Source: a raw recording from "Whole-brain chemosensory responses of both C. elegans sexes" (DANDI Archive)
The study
Adult C. elegans hermaphrodites and males (NeuroPAL strain with GCaMP6s in all neuronal nuclei) were held in the U-shaped trap of a microfluidic chip, with head and tail in one field. Food, pheromone, odour, salt, osmotic and toxic cues were flowed past the nose in random order, each for 15 s followed by 45 s of buffer. The collection was made to compare chemosensory responses across the brain between the sexes.

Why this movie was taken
It is one recording of many, not chosen for what it shows, and may be uneventful. One adult male (20220701_m6) receives isoamyl alcohol 1:1,000,000 (weak odour) from 15.0 to 30.1 s, its first presentation in the recording; buffer flows before and after. Left panel: whole field, head on the left (nose up), tail on the right, mid-body out of view; green is GCaMP6s (brighter means more calcium), magenta a calcium-insensitive red marker of neuronal nuclei; 0.4 µm per pixel. Right panel: the same head enlarged 2x, GCaMP6s alone in gray. Small specks along the body can be gut autofluorescence. 160 frames, about 0.38 s apart, 0 to 59.77 s. Each is a maximum projection of 23 smoothed spinning-disk planes, so nuclei at different depths can overlap. Contrast is fixed; motion and bleaching are uncorrected.

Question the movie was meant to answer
Does calcium in head or tail neuronal nuclei change around the odour delivery, and if so where, when and in which direction?

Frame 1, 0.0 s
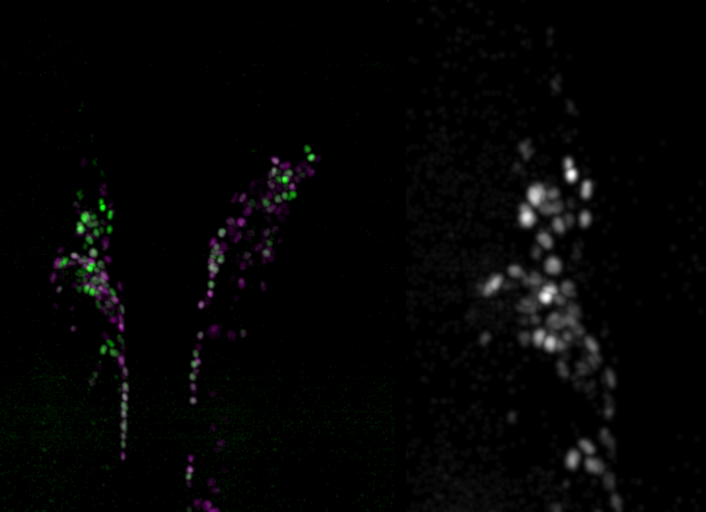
The nervous system of an adult male worm is at rest in flowing buffer, 15 s before the odour arrives. In the head, neuronal nuclei form an anterior group and a denser, more posterior group, probably the ganglia in front of and behind the nerve ring, where sensory neurons, interneurons and motor neurons connect. A single file of ventral-cord motor neuron nuclei runs back from the head, and a similar file leads into the tail ganglia, which in males are enlarged by sex-specific neurons for mating.

GCaMP6s sits in the nuclei, so it reports neuronal calcium with some delay and smoothing. In other work, weak isoamyl alcohol attracts worms mainly through AWC, which quiets when odour arrives and rebounds when it leaves; a response here could therefore be a fall followed by an off-response. No neuron is identified here.

GCaMP is already uneven: several nuclei in the anterior group, a compact pair in the posterior group and a few at the tail tip are bright, while many neighbours are dim and dominated by the red marker. This could mean tonic activity in some cells, but reporter expression and overlapping nuclei could also produce it, so only changes over time will distinguish them.

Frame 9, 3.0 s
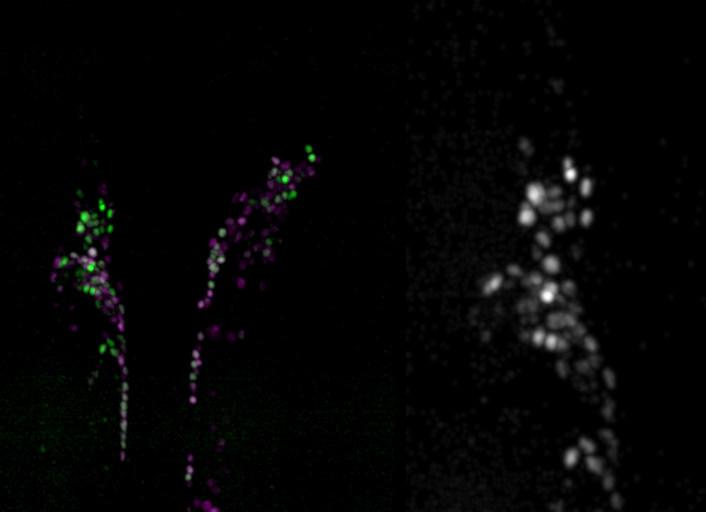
The male's nervous system is at rest in buffer, but many of its nuclei begin to change their depth relative to the imaged planes in the last second of this interval. The calcium-insensitive marker rises together in nuclei of the head and the tail base: it almost doubles in the large nucleus at the front of the posterior group, in a dimmer nucleus just behind it and in a tail-base nucleus, from about 1.5 s on. Nothing moves sideways by more than about 0.2 µm. A marker that does not sense calcium, changing in both ends of a folded worm at once, points to a shift in depth of the whole animal or of the focal planes, not to a local head contraction.

GCaMP6s follows in the same cells, by about half in the dimmer nucleus and only slightly so far in the large one, so these rises are not evidence of activity. The bright anterior nuclei, the compact posterior pair and the tail-tip cells keep their rank, which fits sustained calcium or high expression; 3 s is too short to separate these.

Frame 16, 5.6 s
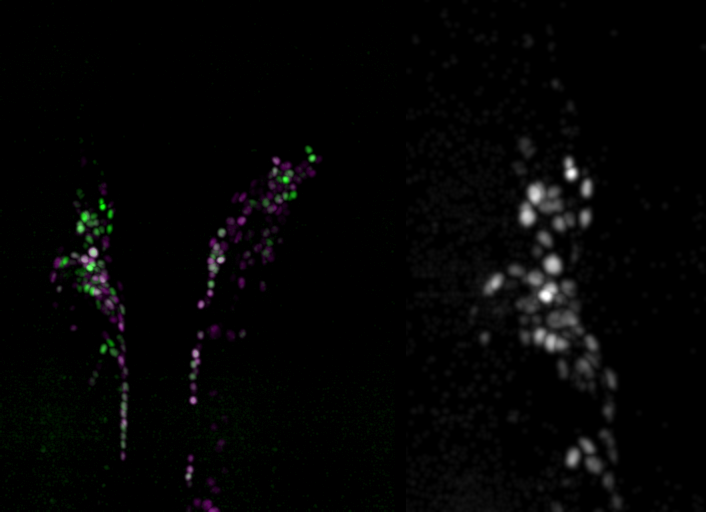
The male's nervous system is still in buffer, 9 s before the odour, and a joint brightening spreads through nuclei of both head and tail. The large nucleus at the front of the posterior group gains about 50% in GCaMP6s between 3.0 and 5.6 s, and the dimmer nucleus behind it, several nuclei at the rear of that group and nuclei at the tail base also brighten. Some ventral-cord nuclei behind the head dim at the same time.

The calcium-insensitive marker rises with GCaMP6s in the brightening cells, reaching the top of its range in the large nucleus, and falls in the dimming ones. The worm, or the set of imaged planes, is therefore probably shifting in depth so that some nuclei are sampled through their centres and others less so; a coordinated calcium event would not move the marker. The bright anterior nuclei and the tail-tip cells, whose marker signal stays nearly steady, also hold steady in GCaMP6s. This is the best evidence here that the network itself is quiet.

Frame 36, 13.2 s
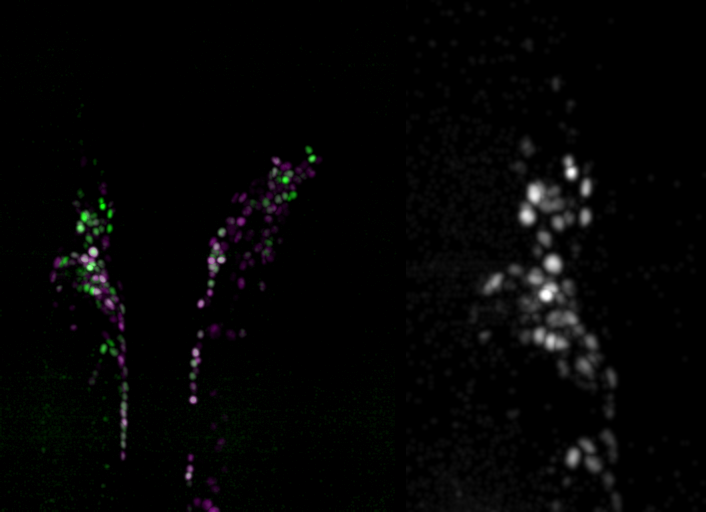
The male's nervous system remains quiet until just before the odour: the depth-related brightening of head and tail-base nuclei levels off by about 8 s, and no cell shows a GCaMP6s change that its calcium-insensitive marker does not share. The large nucleus at the front of the posterior group now holds nearly twice its starting GCaMP6s. The elongated nucleus on the flank hardly changes, by less than 5%; the small nucleus beside it is the one that has dimmed, by about a quarter since the start, together with its marker. One tail-base nucleus starts to brighten in both signals after about 12 s, so any peak it reaches around odour onset would not be a response.

A diffuse, marker-only patch appears on the side of the body opposite the ventral cord between 8.6 and 11.7 s and then fades. It is larger and hazier than a nucleus and has no clear GCaMP6s counterpart, so it is probably not a neuron; gut contents or other tissue passing through the imaged depth is a guess.

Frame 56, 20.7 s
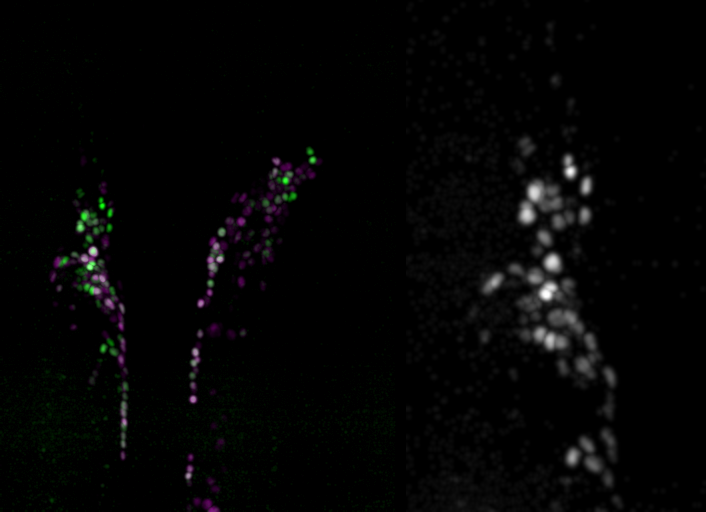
Nearly 6 s into its first weak isoamyl alcohol exposure, the male's nervous system shows no detectable calcium response in the nuclei whose calcium-insensitive marker is steady. Their GCaMP6s scatters by about 7 to 8% across odour onset, no more than across arbitrary moments in the same minute. The bright anterior nuclei and the tail-tip cells keep their rank.

The more anterior member of the compact pair is at most about 10% brighter than just before the odour. It had already gained in buffer while the pair's marker signal tripled, and the two nuclei overlap, so this is weak support for an odour-evoked rise. One tail-base nucleus peaks at about 15 to 17 s, having risen by half since 12 s, and a ventral-cord nucleus behind the head brightens towards 20 s; both do so in the marker too, and the first began before the odour. An AWC-like fall is not evident, though AWC is unidentified and a small decrease in a dim or overlapped nucleus could be missed; odour removal at 30.1 s offers a second test.

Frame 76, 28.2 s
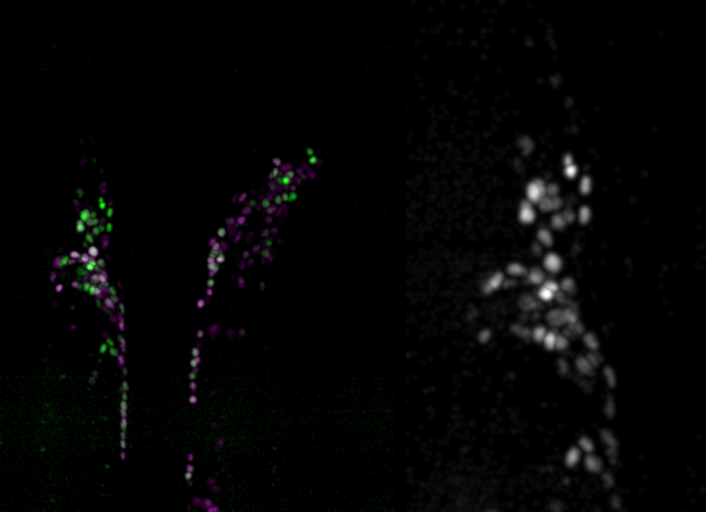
The male's nervous system stays near baseline through almost the whole odour pulse: no neuron with a steady calcium-insensitive marker shows a large calcium rise or fall by 28.2 s. The bright anterior and tail-tip nuclei keep their rank while fading slightly, as bleaching would do. The compact pair shows no sustained further climb, so the small increase of its more anterior member has not become a response.

The visible change is on one flank of the posterior group, where the small nucleus beside the elongated one and an isolated nucleus farther back brighten, mostly after about 24 s. The isolated nucleus more than doubles in GCaMP6s, but its calcium-insensitive marker nearly triples, and the other nucleus gains in both as well. A shift that brings these nuclei into better-sampled depth explains this more simply than odour-evoked calcium, although a small calcium component cannot be excluded. At the very end the large nucleus at the front of the group begins to dim. No AWC-like fall is identifiable, so odour removal at 30.1 s remains the next test.

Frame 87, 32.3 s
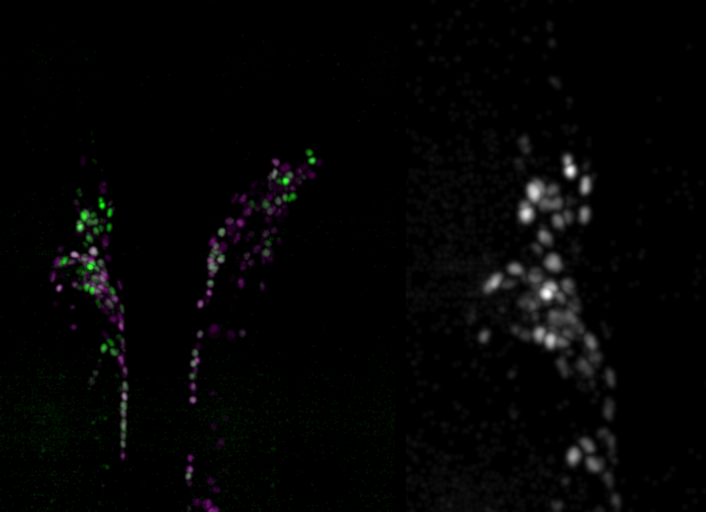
In the first 2 s after the odour is withdrawn at 30.1 s, the male's nervous system shows no clear off-response: no nucleus with a steady calcium-insensitive marker brightens. The bright anterior nuclei and the tail-tip cells hold their rank across the switch to buffer. In other work AWC rebounds when odour leaves, but calcium must build up in the nucleus before this reporter shows it, so 2 s is too early to rule out a slow or small rebound.

A joint change in depth coincides with the switch. From about 27 s, before the odour leaves, the large nucleus at the front of the posterior group and its smaller neighbour lose roughly 30% of their GCaMP6s, the anterior member of the compact pair loses about a quarter, and nuclei at the tail base dim with them. A ventral-cord nucleus behind the head instead brightens by more than half around 30.4 s. Its timing mimics an off-response, but its marker rises several-fold, as the marker falls in the dimming cells. The worm or the imaged planes have probably moved in depth, and this movement could hide a real response in the affected cells.

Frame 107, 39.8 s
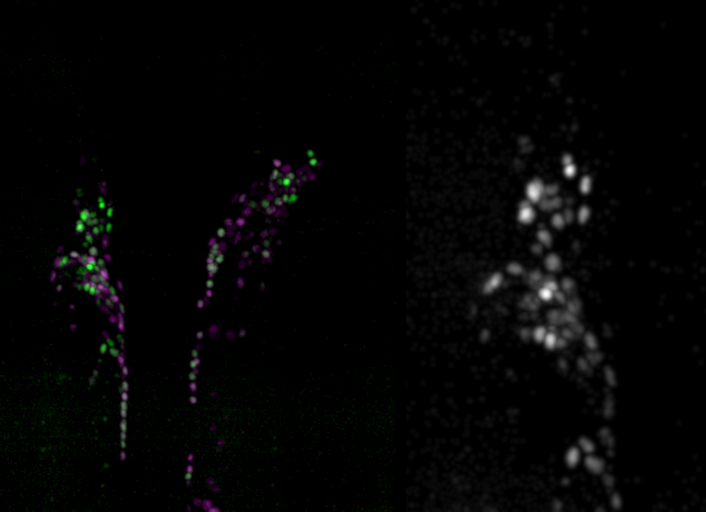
The male's nervous system shows no identifiable off-response in the first 10 s after odour withdrawal. In the roughly half of the measurable nuclei whose calcium-insensitive marker stays steady, no GCaMP6s rise exceeds about a fifth. A large AWC-like rebound in one of these cells is therefore unlikely, but a weak one, or one in a nucleus that is changing depth, could still be hidden. The bright anterior nuclei, the brighter member of the compact pair and the tail-tip cells keep their rank.

The depth change continues. The large nucleus at the front of the posterior group loses another third of its GCaMP6s and is now below its level at the start of the recording, and tail-base nuclei fall too, all with their marker. The small isolated nucleus on the flank also returns to its earlier faint level, mostly between 32.3 and 35 s. Its rise and fall around the end of the pulse could resemble a delayed calcium response, but its marker makes the same excursion. Since head and tail base change together, a shift of the whole worm or of the imaged planes fits better than a roll of the head alone.

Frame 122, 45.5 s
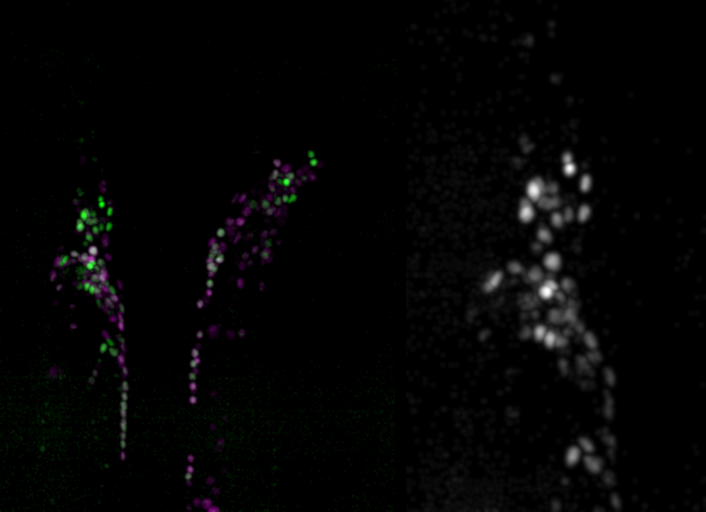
The male's nervous system stays quiet, and the depth change that began late in the odour pulse reverses between about 43.5 and 45.5 s. This is 13 to 15 s after odour withdrawal, and no head or tail neuron with a steady calcium-insensitive marker has developed a gradual GCaMP6s rise that would suggest a late off-response. The bright anterior nuclei, the brighter member of the compact pair and the tail-tip cells keep their rank.

The large nucleus at the front of the posterior group, the dimmer nucleus just behind it and nuclei at the tail base brighten again, and their marker doubles or nearly so over the same seconds. The head nuclei move about 0.2 to 0.3 µm toward the nose, while the tail hardly moves sideways. The worm's head probably makes a small movement as the whole field changes depth, which explains these joint rises better than odour-evoked calcium. The diffuse marker-only patch seen before the odour returns at about 44 s on the side of the body opposite the ventral cord; having appeared before the odour too, it is not tied to it.

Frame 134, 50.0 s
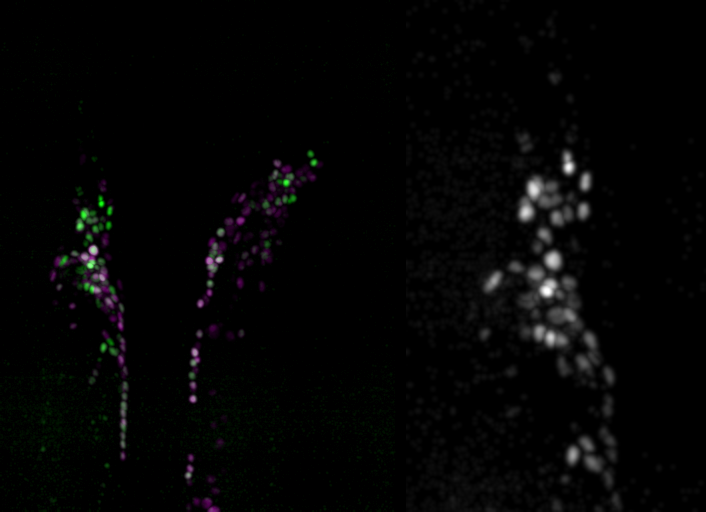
The male's nervous system stays near baseline, now 20 s after odour withdrawal, and no neuron with a steady calcium-insensitive marker develops a late GCaMP6s rise. The bright anterior nuclei, the compact posterior pair and the tail-tip cells keep their rank, so a delayed off-response strong enough to stand out is increasingly unlikely.

The large nucleus at the front of the posterior group, the dimmer one just behind it and nuclei at the tail base go on brightening until about 48 to 50 s, in GCaMP6s and in the calcium-insensitive marker. They return close to the levels they held before and during the odour, so the worm or the imaged planes are probably back near the earlier depth. This is a recovery of sampling rather than new activity, though a small calcium component remains possible. The head nuclei keep their small noseward displacement. The diffuse marker-only patch opposite the ventral cord fades by about 48 s, as it did before the odour.

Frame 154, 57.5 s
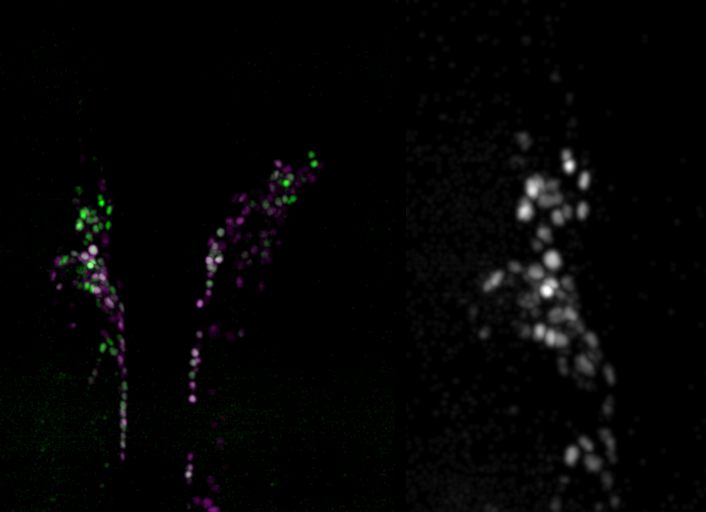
The male's nervous system remains near baseline through 57.5 s, more than 27 s after odour withdrawal, with no late GCaMP6s rise or fall standing out in nuclei whose calcium-insensitive marker is steady. The bright anterior nuclei, compact posterior pair and tail-tip cells keep their rank across the recording so far, which fits high reporter expression or sustained calcium that weak isoamyl alcohol does not visibly alter. They have faded slowly, many by 10 to 25% since the start, without a step at odour onset or removal, as bleaching would produce.

The large nucleus at the front of the posterior group and the tail-base nuclei that changed with it stay bright in both signals, so the worm is again at about the depth it had during the odour. A tail-base nucleus brightens briefly near 52 s, but its marker more than doubles. The elongated lateral nucleus changes by only about 5%, within the general fading.

This single presentation therefore shows no clear odour-evoked response. That does not mean the male failed to sense the odour: a weak AWC signal could be hidden by overlap, depth change or nuclear smoothing.

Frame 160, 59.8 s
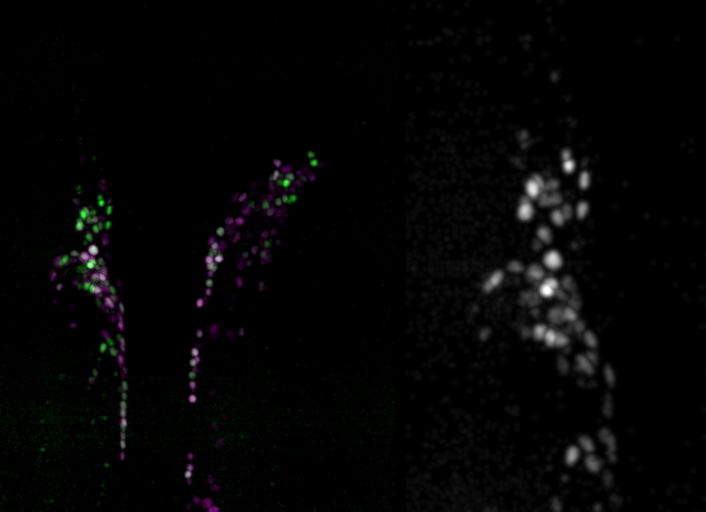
The male's nervous system ends the recording at baseline: from 57.5 to 59.8 s, almost 30 s after odour withdrawal, no head or tail neuron shows a GCaMP6s change larger than frame-to-frame flicker. The large nucleus at the front of the posterior group stays bright and the elongated lateral nucleus dims no further. Both have therefore settled, as expected if the worm is now holding still in depth, although steady calcium would look the same.

Across the minute, the changes that stood out occurred in head and tail base together or were shared with the calcium-insensitive marker, and none clearly followed odour onset or removal. The best candidate, one member of the compact posterior pair, gained at most about 10% after onset, no more than the usual scatter. Repeat presentations, with each nucleus tracked in the original planes, identified and corrected for motion, would be needed to tell a weak AWC response from no response.

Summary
The male's nervous system stayed close to baseline for the whole minute. Sensory endings at the nose should detect the odour and pass signals through the head ganglia to interneurons and motor neurons; GCaMP6s reports calcium in the nuclei, slowed and smoothed. The bright anterior nuclei, the brighter member of the compact pair and the tail-tip cells kept their rank while fading slowly, many by 10 to 25%, as bleaching would do. The large changes came from depth. In buffer, between about 1.5 and 8 s, nuclei in the head and tail base brightened together with their calcium-insensitive marker, the large nucleus at the front of the posterior group nearly doubling. From about 27 s, just before odour removal, they dimmed, while some ventral-cord nuclei brightened, and between about 43.5 and 50 s they recovered. Two flank nuclei brightened after about 24 s and faded again, also with their marker. No onset response or rebound appeared, and the system ended at baseline at 59.8 s.

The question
The movie answers this partly. No large or widespread calcium change in head or tail follows odour onset or removal. Where the marker was steady, about two thirds of measurable nuclei across onset and half across removal, GCaMP6s scattered by 7 to 8%, no more than at arbitrary times; a 50% rise or 30% fall at onset would nearly always have shown. The earlier candidate, the anterior member of the compact pair, gained at most about 10% after onset, after a larger gain in buffer, and lost about a quarter around 30 s as its neighbours changed depth, so it is not convincing. Around odour removal the depth change could mask or mimic a response in the cells it affects. I saw no AWC-like fall or rebound, but AWC was not identified. Weak or hidden responses, and this male's ability to smell the odour, remain undecided from one presentation.

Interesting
1. One shared time course explains about two thirds of the change in the calcium-insensitive marker, across head, tail base and ventral cord, with some nuclei moving oppositely. Two other males given the same odour show similar shared swings at other times. This suggests a recurring depth or focus shift of the whole field. High confidence that it is not calcium, low in its origin; track nuclei through the original planes.

2. The anterior head nuclei move noseward by about 1.5 µm over the minute, with a faster step near 45 s, and the tail-tip nuclei move about as far toward the body, while ventral cord and tail base shift only 0.3 to 0.5 µm. The worm is therefore not simply sliding; the head may be slowly extending and the tail shortening as muscle tone changes, or flow may be pulling them. Moderate confidence in the movement, low in its cause; compare buffer-only recordings and muscle calcium.

3. The ganglia show no coordinated switching of many neurons, although other work on immobilised worms often finds spontaneous brain-wide states. This male may be in a quiescent state, which adults held in microfluidic chambers enter spontaneously [PMC6834590], or nuclear signals may be too smoothed. Low confidence; identify command interneurons and examine longer, motion-corrected traces.

